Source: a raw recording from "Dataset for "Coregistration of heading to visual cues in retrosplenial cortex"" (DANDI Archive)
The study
The authors ask how retrosplenial cortex aligns the sense of heading with visual landmarks. Awake mice are head-fixed under a two-photon microscope inside a round, air-floated chamber with cues on its wall, and heading relative to the wall is varied.

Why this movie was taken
It is one of many recordings in the collection, not chosen for what it shows, and may be uneventful. Female mouse SKKS091 (Slc17a7-Cre; TITL-GCaMP6s) expresses GCaMP6s in excitatory neurons; brightening reports calcium rises from firing. A motor turns the wall and floor around the mouse, with the first of two cue sets, in the first rotation block. Lighting during the clip and cue positions are not given. Single grey fluorescence panel, 1.63 µm per pixel (about 780 µm across), 150 frames 0.4 s apart, 0-59.6 s. Heading starts at 88 degrees; full turns end at 17.9, 35.6 and 53.2 s. The clip is an excerpt (raw frames 473-1072 of 7550), with 4 frames averaged into each, central crop reduced, lightly smoothed, fixed contrast. Sideways motion was corrected; focus shifts and any bleaching were not. Timing assumes 10 frames/s as in the paper; the file states about 20. The view may be rotated or mirrored.

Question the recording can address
Does the fluorescence of individual cells vary during the rotation, and does any variation relate to heading?

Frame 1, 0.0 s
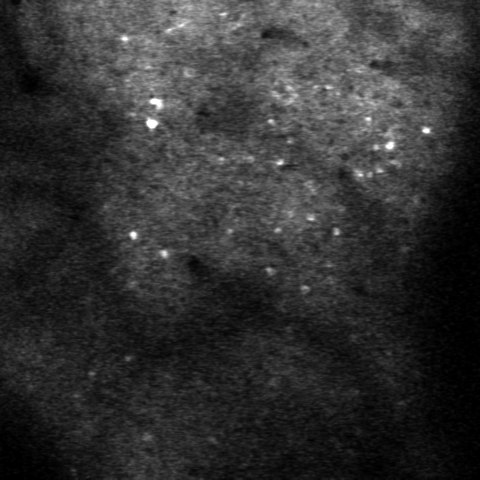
Retrosplenial cortex sits where visual cortical input meets spatial signals from the hippocampal formation and head-direction signals from the anterior thalamus, so it is well placed to anchor heading to landmarks. In a freely turning animal, vestibular, motor and visual signals change together. Here the head is fixed while the motor turns wall and floor, so vestibular turning signals should be largely absent, leaving visual (if lit), tactile or self-movement cues. When an excitatory neuron fires, calcium enters and GCaMP6s brightens, then fades over roughly a second or more, so brief spikes appear as prolonged glows. A heading-related cell should brighten near the same angle on successive turns, about every 18 s; a spontaneous, arousal-driven or locomotion-driven cell need not.

At 88 degrees, a sparse set of compact spots, the larger about 15 µm across and soma-sized, stands out from diffuse signal, probably neuropil of dendrites and axons plus out-of-focus cells. Smaller spots and one short bright line may be neuronal processes. Blood vessels probably make the dark curved gaps and, lying above, shade the broader dim zones, so dimness there need not mean silence. One frame cannot separate firing cells from those with steadily high indicator or resting calcium.

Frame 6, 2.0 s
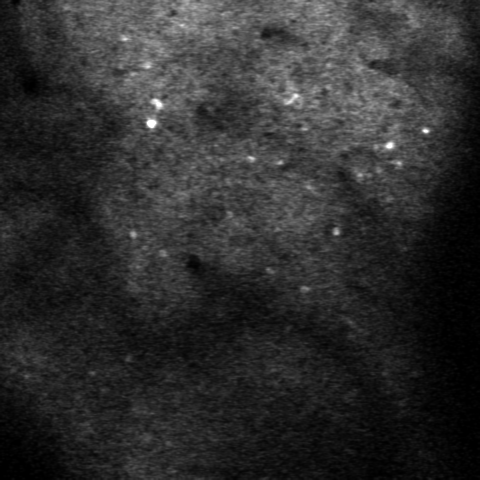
Different excitatory cells are changing their calcium in different directions while the wall turns through about 40 degrees. Several compact cells bright at the start fade over 1-2 s, including the pair in the lower left of the active tissue and a few near its centre. This suggests calcium being cleared after firing that began before the clip. Meanwhile, one central cell brightens within 0.4 s, holds, then begins to weaken, while a neighbour about 50 µm away fades. A short, bent structure higher up lights from about 0.8 s and stays bright, probably a dendrite or closely apposed processes rather than one soma.

The brightest pair and a few other spots hardly change, so bleaching or a uniform focus shift alone is unlikely; steady brightness could mean sustained firing or high resting indicator. The shared fading could follow a preferred heading, but also a bout of arousal or movement; only later turns can tell.

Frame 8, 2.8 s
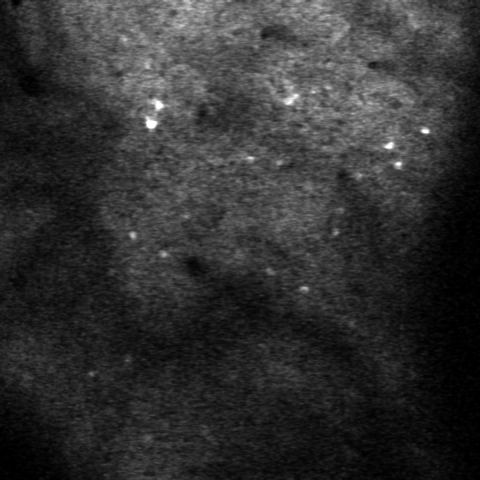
One excitatory neuron, in the cluster along the right flank of the active tissue, probably fires a burst: its soma-sized spot rises sharply between 2.0 and 2.4 s and stays bright at 2.8 s. Such a fast rise and hold fits calcium entering during spikes and then outlasting them, though continued firing would look the same. Its two bright neighbours, roughly 35 and 70 µm away, change little, so the rise is not a regional one.

About 150 µm away, toward the tissue centre, another cell that had glowed steadily since the start begins to dim, losing roughly a third of its signal above background by 2.8 s, probably as its firing slows or ends and calcium starts to be cleared. The wall turns only about 16 degrees meanwhile, so these opposite changes could reflect different preferred headings or simply independent activity. The upper cell of the brightest pair changes outline, hinting at slight tissue movement or focus shift, so the weaker flickers are not safe to read as firing.

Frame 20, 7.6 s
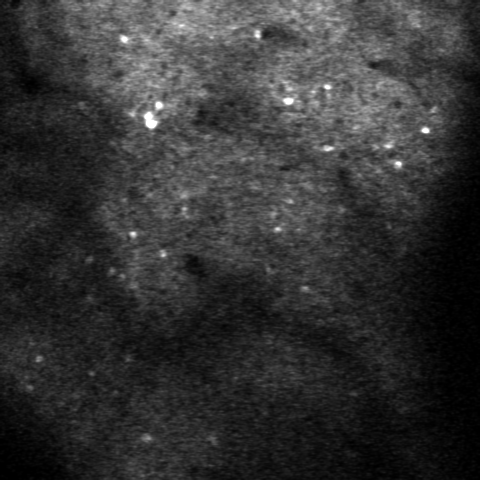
Excitatory neurons take turns becoming active as the wall sweeps through nearly 100 degrees. A cell about 100 µm inward from the right-flank cluster jumps from near background between 3.6 and 4.4 s, stays bright to about 6.8 s, then weakens, probably as a burst or sustained firing gives way to calcium clearance. A cell lower in the tissue peaks near 4.4 s and fades within a second or two. Others follow: an upper-left cell from about 6.0 s, one near the upper centre from about 6.4 s and clear by 6.8 s, and one touching the brightest cell, which climbs from about 6 s and is bright by 7.2 s. A cell at the edge of the upper vessel gap brightens only at 7.6 s.

The staggered onsets fit neurons with different preferred headings, but one partial turn cannot exclude independent firing, and the cluster of late onsets could reflect arousal or movement. Diffuse neuropil signal changes little, arguing against a general focus shift. The brightest pair's upper cell dims and recovers, so it is not constant; the bent structure now looks more like a soma, perhaps with a process.

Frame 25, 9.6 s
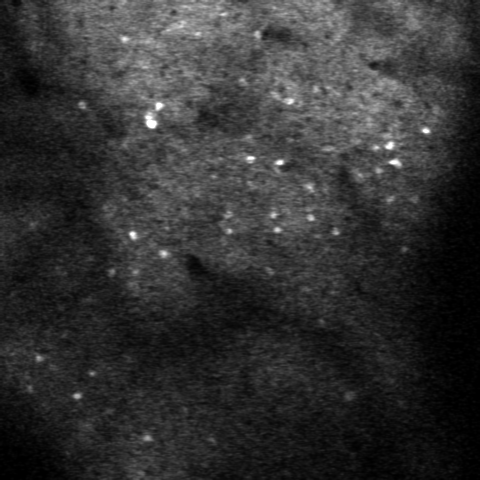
A new group of excitatory neurons becomes active as previously active ones fall quiet, while the wall turns about 40 degrees. One central cell brightens sharply by 8.0 s and then dims gradually, as expected when GCaMP6s outlasts a burst. The lower-left pair that faded as the clip began strengthens again by 8.0-8.4 s, so its activity is not confined to the starting heading. Around 8.8-9.2 s, roughly half a turn from the start, about half a dozen central cells within some 150 µm light up nearly together; one had been rising since 8.4 s. Two members of the right-flank cluster also strengthen, and one far lower-left cell climbs from 8.4 s. Meanwhile the cell inward of that cluster loses about half its glow.

Such clustered onsets could mean shared heading preference or common drive from a cue or arousal. Several steadily bright cells persist, and the diffuse texture and vessel gaps stay alike, arguing against a large focus shift, though a small one could still add to the weaker onsets.

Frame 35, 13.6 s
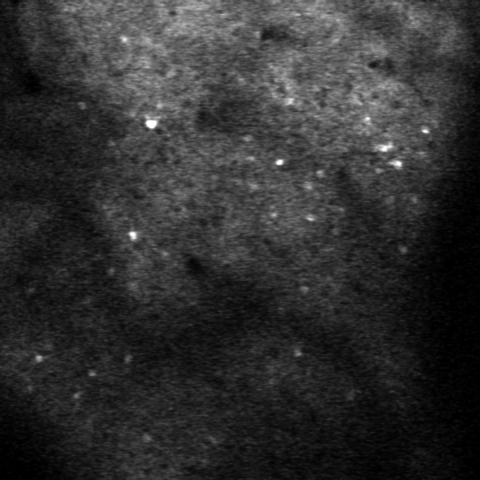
The group of excitatory neurons that lit together near half a turn is largely falling quiet, and others replace them, while the wall turns about 80 degrees. Most of that group dims between 9.6 and 11.6 s, a pace consistent with calcium clearance after firing. They do not behave as one unit: one member stays visible beyond 12 s, and another dims, then recovers by 12.8 s. Of the lower-left pair, the cell nearer the vessel gap fades by 13.6 s while its partner stays bright. Shared drive may therefore have been brief, or the cells' heading preferences only partly overlap.

The upper partner of the brightest cell and one central cell also fade. The adjacent central cell weakens, then brightens again by 12.0 s, suggesting renewed firing. A cell to its right is active from 11.2 to 12.8 s, an upper-left cell flashes near 11.2 s, and part of the right-flank cluster strengthens from 11.2 s; another cell above it and one in the dim lower tissue appear by 12.8 s.

These opposing changes argue against uniform focus drift or bleaching, but heading tuning still needs repeated turns.

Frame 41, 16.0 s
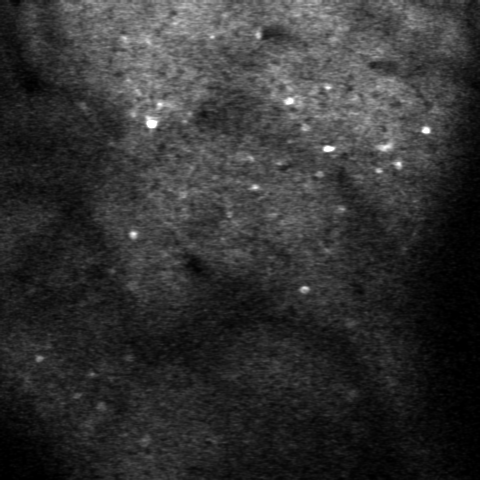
One excitatory neuron about 100 µm inward from the right-flank cluster starts a strong calcium rise at 14.0 s, is intensely bright by 14.4 s and stays so. Its sharp onset and hold suggest repeated firing, though a saturated display could hide some decay. By position it is the cell that jumped at about 4 s. It has therefore been strongly active twice, roughly 200 degrees apart within one turn, which does not fit a single narrow heading preference. Two preferred headings, as some rat retrosplenial neurons show in symmetric surroundings (PMC9761682), a response to repeated cues, or activity unrelated to heading remain possible.

Other cells hand over in the next 45 or so degrees. The central cell that had reactivated fades over about 2 s, as expected for calcium clearance, and two weaker cells below it dim sooner. The bent cell strengthens, a cell below it peaks near 15.6 s, and others brighten near the centre and lower down. The cell at the edge of the upper vessel gap, active near 7.6 s, lights again by 14.8 s, another case of two active periods within one turn.

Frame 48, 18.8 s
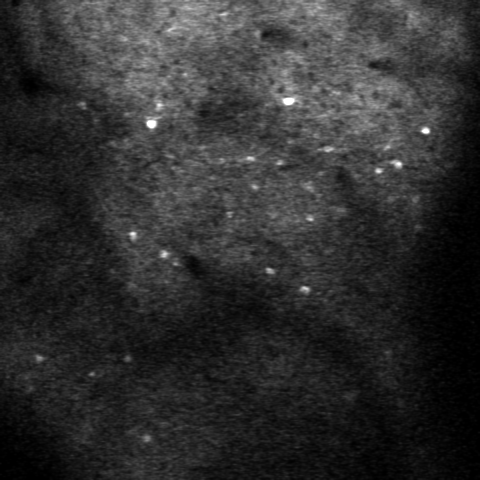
The population returns to its starting heading at 17.9 s, giving the first chance to look for repeated responses. Three cells in a row lead to the lower vessel gap. The outer and middle ones were the pair bright as the clip began. The outer has stayed bright; the middle one returns from 16.4 s and peaks at 18.4 s. The one nearest the gap, dark at the start, lights at 18.0 s. The row thus repeats only in part, and its outer two were also bright near the half-turn. Two central neighbours active near the start also return by 18.4 s, which supports heading preference, although both had been active elsewhere in the turn. The bent cell dips at 16.8 s and recovers by 17.6 s.

Meanwhile, the intensely bright cell inward of the right-flank cluster loses about a third of its glow by 17.6 s and half by 18.8 s, a slow decline that suggests firing tapered rather than stopped at once. The central spots look drawn out sideways from 18.4 s, but the tissue shifts by less than about 1 µm, so fine processes may explain this as well as movement.

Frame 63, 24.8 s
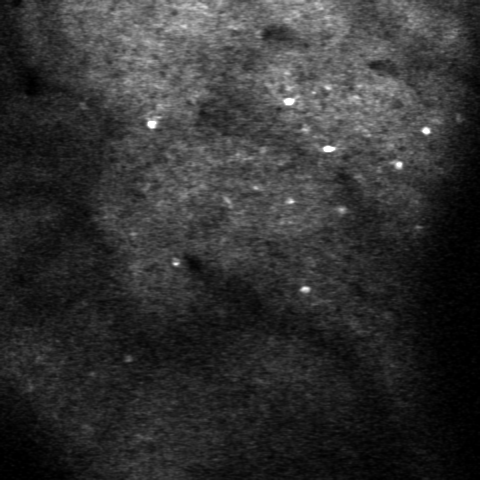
The clearest repeat so far comes from one excitatory neuron as the wall turns through about 120 degrees. The cell inward of the right-flank cluster, never quite dark since its last bout, strengthens by 22.8 s and is intensely bright from 23.6 s. It jumped at about 4 s in the first turn, so its firing recurs at a roughly similar heading, but this rise is about a second or more later than an exact 17.7 s repeat predicts. If its second peak, first seen at 14.0 s, is also tied to heading, it should return near 32 s.

In the row beside the lower vessel gap, the middle cell fades by about 21.6 s while the cell nearest the gap strengthens and stays bright, so these close neighbours are driven separately. The returned central cells also dim, probably as calcium clears.

Other cells take over: one below the bent cell is active from 20.4 s and peaks near 23.2 s, a lower cell strengthens by 21.6 s, and a central cell flashes at 24.0 s, already weaker at 24.8 s. These sequences suggest heading preference in some cells, but a single repeat cannot exclude arousal or movement.

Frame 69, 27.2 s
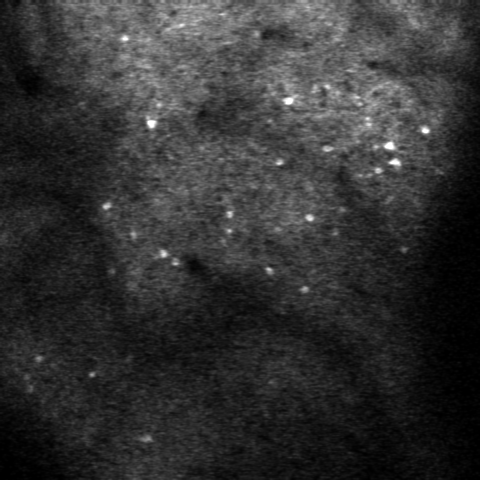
Near the half-turn heading, many excitatory neurons again become active within about a second, as a group did at about 9 s, roughly one turn earlier. A right-flank cell appears faintly at 25.6 s and is intensely bright by 26.0-26.4 s. Cells at the left tissue edge, beside the lower vessel gap and in the far lower left follow by 26.4 s, and several central cells follow by 27.2 s. About half of the nearly 30 spots that rise here also rose in the earlier group, where chance would give two or three. The same cells therefore tend to be recruited, which supports heading-linked or cue-linked drive.

The cell inward of the right-flank cluster fades only from about 26.8 s, some 1.5 s later in the turn than before. Since its onset was late by a similar amount, the whole bout has shifted by roughly 30 degrees.

Opposing changes favour real firing. The diffuse texture and vessel gaps stay much the same through this recruitment, so a focus shift recurring each turn is unlikely to produce it, although a small one could affect the weakest spots.

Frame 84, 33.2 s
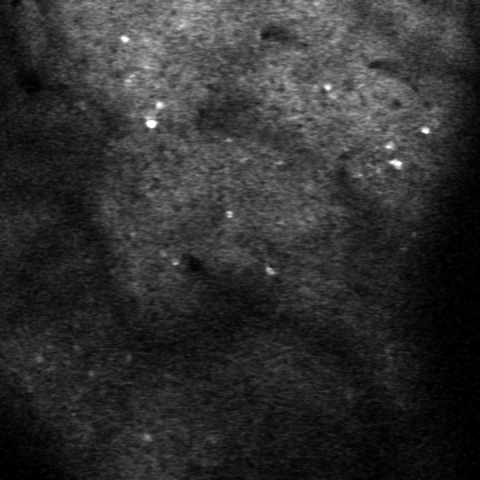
The neurons that became active near the half-turn heading mostly fall quiet as the wall turns another 120 degrees or so, as a group did one turn earlier. Before that, a few more join: an upper-left cell that flashed near 11 s flashes again at 28.4-29.2 s, close to one turn later. The bent cell is gone by 29.2 s, and cells at the left edge and near the lower vessel gap follow over several seconds, in keeping with staggered ends of firing plus calcium clearance.

An important prediction fails: the cell inward of the right-flank cluster stays near background at 32.0 and 33.2 s, so its strong 14 s response was probably not tied to heading alone. The brightest cell's upper partner reappears by 28.0 s, whereas the cell touching the brightest one, bright near 7.6 s, has risen only weakly this turn.

Other cells hand over locally. A central cell jumps at 29.2-29.6 s and is weak by 33.2 s. Below it, one cell flashes at 28.4-29.2 s while another about 55 µm away dips, then recovers by 30.4 s, which argues for cell-specific firing. Heading-linked activity remains plausible for some cells, but its timing is not strict.

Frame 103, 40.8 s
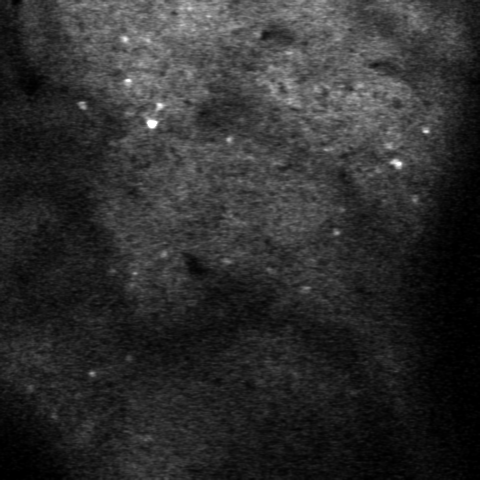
Only some excitatory neurons pass a third test of repeatability as the wall turns through about 155 degrees, crossing the starting heading at 35.6 s. A central cell that lit at 0.4 s and at 18.4 s brightens again at 36.4-36.8 s, each time about a second or less after the starting heading, though more weakly now. The row beside the lower vessel gap does not repeat cleanly: the cell nearest the gap is bright at 34.4-35.6 s and fades by about 38 s, the middle one is only weak, and the outer one stays dark. The bent cell recovers only partly, peaking weakly near 36 s.

Other cells follow their own time courses. An upper-left cell lights at 33.6 s and stays bright for over 6 s. An upper-centre cell about 70 µm from the bent one is strong until about 38 s. A cell below the right-flank cluster jumps by 35.6 s, then drops by 36.8 s, consistent with a burst and calcium clearance. Another central cell dims, recovers by 36.8 s and fades after 38.4 s. About 100 µm inward of the right-flank cluster, where one cell fired in both earlier turns, only a weak glow appears from 38.0 s and fades by 40.8 s.

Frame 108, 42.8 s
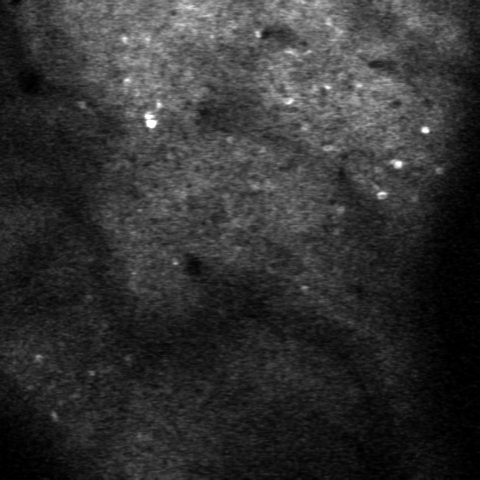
A set of excitatory neurons becomes active as the wall turns about 40 degrees towards the half-turn heading, while others quieten. The cell touching the brightest one appears abruptly at 42.8 s. It became bright at 7.2 s in the first turn, so two full turns later fits almost exactly, yet it rose only weakly in the second turn: similar heading, unequal response. An upper-centre cell also brightens at 42.8 s; it did so near 6.6 s and 24.8 s, so its onsets recur within about a second of one turn apart. The nearby bent cell strengthens from 42.0 s. This supports heading-linked drive in some cells, with strength and timing that vary between turns.

A right-flank cell strengthens by 41.2 s, and a cell below that cluster jumps within 0.4 s at 42.8 s, as a burst would. Meanwhile one central and one lower-right cell dim, probably as calcium clears.

Several small spots also appear together at 42.8 s, over a second before the group onset predicted from earlier turns, so arousal or movement could contribute, and a small focus shift could add to the weakest.

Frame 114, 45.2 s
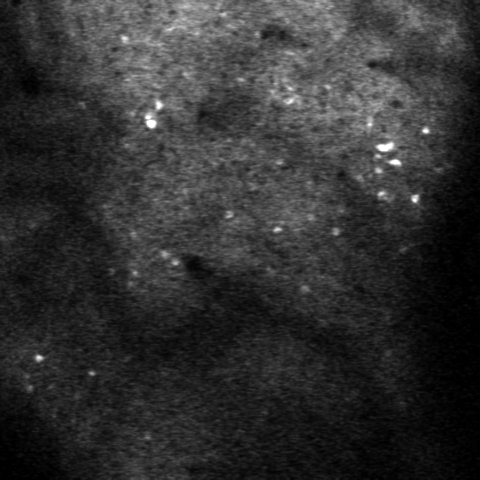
A burst-like wave of activity recruits excitatory neurons as the wall passes the half-turn heading for the third time. In the right-flank cluster, two touching cells are faint or dark at 44.0 s and intensely bright by 44.4 s, then hold. A smaller neighbour rises with them, and a cell at the cluster's lower edge climbs from 44.8 s. Cells beside the lower vessel gap, in the centre and in the far lower left, over 600 µm away, brighten between about 44.0 and 44.8 s.

Earlier group onsets fell near 9 and 26.4 s, so the spacing is close to one turn each time. Membership recurs too: of the roughly 25 spots that rise in each wave, 8 rise in all three, where chance would give less than one. This makes heading- or cue-linked drive more likely, although arousal or movement locked to the cue could do the same. The diffuse texture and vessel gaps show no matching shift, so focus alone is unlikely to produce the wave.

Several cells bright at 42.8-44.0 s, including one in the upper right, fade meanwhile, so some of the earlier onsets preceded this group rather than beginning it.

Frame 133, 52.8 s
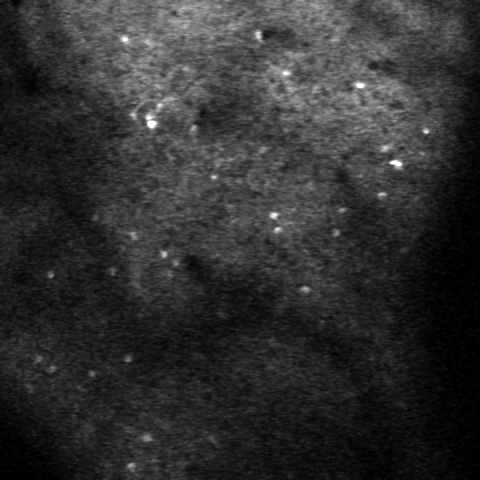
Excitatory activity passes from the half-turn group to another set as the wall turns about 155 degrees, nearly completing the third turn. In the right-flank cluster, one of the two touching cells stays intensely bright until about 50.8 s while the other dims from about 48.8 s and flickers; both are weak by 52.8 s. Six seconds of brightness suggests repeated firing rather than one burst, although display saturation could hide early decay. Their immediate neighbour stays bright, while a cell at the cluster's lower edge dims by 47.6 s, so even close neighbours stop separately.

In the row leading to the lower vessel gap, the middle cell is bright at 47.6-49.6 s, the outer one joins from 48.8 to about 51 s, and the middle one returns at 52.4 s with the cell nearest the gap only faint. This row is therefore active at several headings, and the 52.4 s return cannot be counted as a clean repeat.

An upper-central cell is bright by 51.6 s. By 52.8 s another appears to its right, and a central cell lights beside one already active. A curved process now visible near the brightest cell could reflect dendritic calcium or a focus shift, which may also affect weaker onsets.

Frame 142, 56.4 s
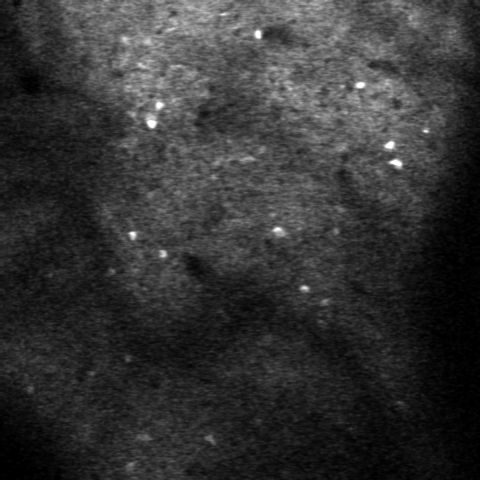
Excitatory activity first declines as the wall passes the starting heading, then partly recovers in a different mix of cells about 60 degrees later. Two central neighbours fade together from 52.8 s and are near background by 55.2 s, consistent with calcium clearance. A cell by the upper vessel gap and one in the upper right become intensely bright by 53.6 s and hold. In the row beside the lower vessel gap, the outer cell strengthens by 53.6 s as the middle one fades. Another central cell brightens weakly at 54.4-54.8 s, its fourth rise within about 1.5 s of the starting heading after those near 0.4, 18.4 and 36.8 s, which makes it one of the more regular cells.

The brightest cell's upper partner lights from 56.0 s. At 56.4 s the lower central cell, the middle cell of the row and a right-flank cell brighten nearly together, the last abruptly enough to suggest a burst. By position it is one of the two touching cells of the half-turn wave, so its responses are not confined to one heading; arousal could also have recruited these cells together.

The curved process vanishes by 53.6 s and a different fine process emerges centrally, so small focus shifts may affect some weak changes.

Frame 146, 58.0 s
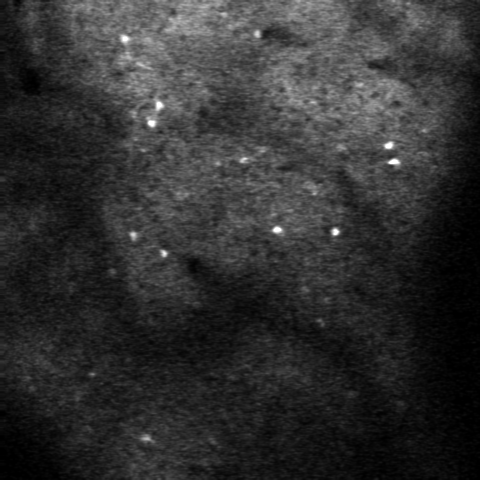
Excitatory activity passes to a different subset of neurons as the wall turns about 33 degrees past the early part of the fourth turn. A cell about 95 µm to the right of the bright lower central cell is barely visible at 56.4 s, clear by 56.8 s and intensely bright from 57.2 s. This fits burst or sustained firing, with calcium held high. By position it is not the inward cell that jumped at about 4 s, which lies some 135 µm away, but the cell that glowed as the clip began and dimmed from 2.4 s. It was dark near this heading in the second turn and rose weakly in the third, so any preference is loose. An upper-left cell strengthens more gradually through 57.6 s.

An upper-right cell and one below the lower central cell lose much of their glow by 57.6 s, and the cell by the upper vessel gap weakens later, probably as calcium clears after firing. The lower central and right-flank cells persist.

These opposing changes favour cell-specific firing. The central process gives way at 56.8 s to a compact spot that then weakens; it sits where a cell flashed near 28.8 s, so brief firing is a likelier reading than a focus shift, though both remain possible.

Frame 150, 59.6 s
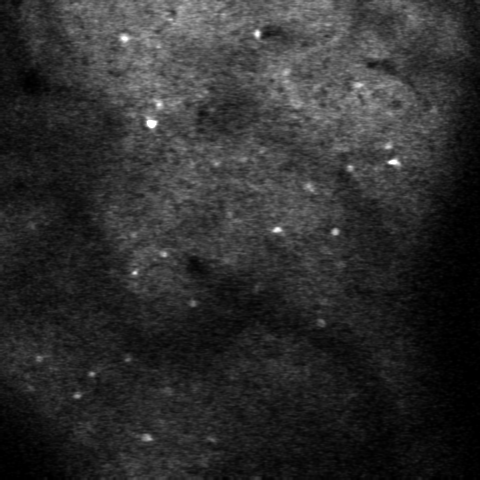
Excitatory activity hands over again as the wall turns another 33 degrees or so. Both active cells near the lower vessel gap dim by 59.6 s, and the upper right-flank cell dims from about 59.2 s while its close neighbour stays bright. The cell that fired from 57.2 s also weakens, so calcium is probably clearing after firing stopped or slowed.

The lower cell of the brightest pair strengthens by 58.8 s as its upper partner dims. A cell just inward of the right flank becomes clear. The cell by the upper vessel gap recovers partly by 59.6 s, within about a second of the headings where it lit in each earlier turn, but it has also been active elsewhere, whereas the upper-centre cell that lit before each half-turn is still dark.

A far lower-left cell jumps at 58.4 s and others there strengthen by 59.2 s, over two seconds before the next half-turn group would be due; a small focus shift could contribute, since fine tissue texture also departs slightly from earlier frames here. The clip ends before that test. Individual fluorescence clearly varies, and some cells recur near similar headings, but loose timing leaves arousal, movement and cue-linked drive unseparated.

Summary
Retrosplenial excitatory neurons receive visual, hippocampal and thalamic heading signals. When they fire, calcium enters and GCaMP6s brightens, outlasting the spikes. With the head fixed, vestibular turning cues are largely absent, so any heading-linked firing here would depend on visual (if lit), tactile or self-movement cues.

Through three full turns and part of a fourth, active cells kept handing over to others, often next to neighbours that did not change. Groups lit near the half-turn heading around 9, 26.4 and 44.4 s, then largely fell quiet over several seconds. One central cell brightened near the starting heading on all four passes (0.4, 18.4, 36.8 and 54.4 s), mostly more weakly each time. Other cells were less regular. In a row of three beside the lower vessel gap, the outer two were bright at 0 s but also near the half-turn, and the third, dark at 0 s, was the strong one at 34.4-35.6 s. A cell inward of the right flank was active near 4, 14 and 23 s, not at 32 s and only weakly at 39 s. A few cells, notably the brightest, glowed almost throughout, from sustained firing or high resting indicator. Opposing changes among neighbours and stable diffuse texture favour real activity, although small focus shifts may cloud the weakest spots.

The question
The movie answers the first part clearly: individual cells vary during rotation. It answers the second in part. The overall pattern of active cells resembles itself most after 18.0 s, close to one turn. About 27 of 200 fluctuating spots repeated their time course across the three turns better than 99% of shuffled versions (about 2 expected), against 3 of 132 in a recording of the same mouse with the heading held still. The effect is not universal: in two other rotation recordings, 11 of 195 and 2 of 173 spots did so. Of the roughly 25 spots rising in each half-turn wave, 8 rose in all three, where chance would give less than one. Most cells still vary: a left-edge cell is strong only at 27.2 s, cells below the right flank only in the third wave, and a right-flank cell bright in all three waves also fires elsewhere. Activity thus follows position in the turn for a minority of cells, but three turns at constant speed cannot separate heading from cue-locked movement, arousal or a subtle rhythmic focus shift.

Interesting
1. Half-turn recruitment recurs with a repeating core and changing extra members. A shared cue or arousal could drive a population from which different cells join each turn. I am fairly confident in the recurrence, less in the cause. Test: many turns, cues moved or lights off, pupil and locomotion recorded, with a calcium-independent label to detect focus shifts.

2. A central cell bright at 0 and 9.6 s is weaker at 27.2 s, faint at 45.2 s and not evident at 59.6 s, and the cell tied to the starting heading also weakens, while right-flank cells stay strong. This could be adaptation, representational drift or local focus change; diffuse signal does not fall steadily, so general bleaching is unlikely. Confidence is low. Test: track these cells across the full recording with repeated depth stacks.

3. Neighbouring cells within about 25-100 µm start and stop independently, as in the row beside the vessel gap, suggesting intermixed response preferences rather than a smooth heading map. Confidence is moderate for independent timing, low for tuning. Test: compare preferred headings with cell distance in unsaturated, neuropil-corrected traces, cross-validated across turns.

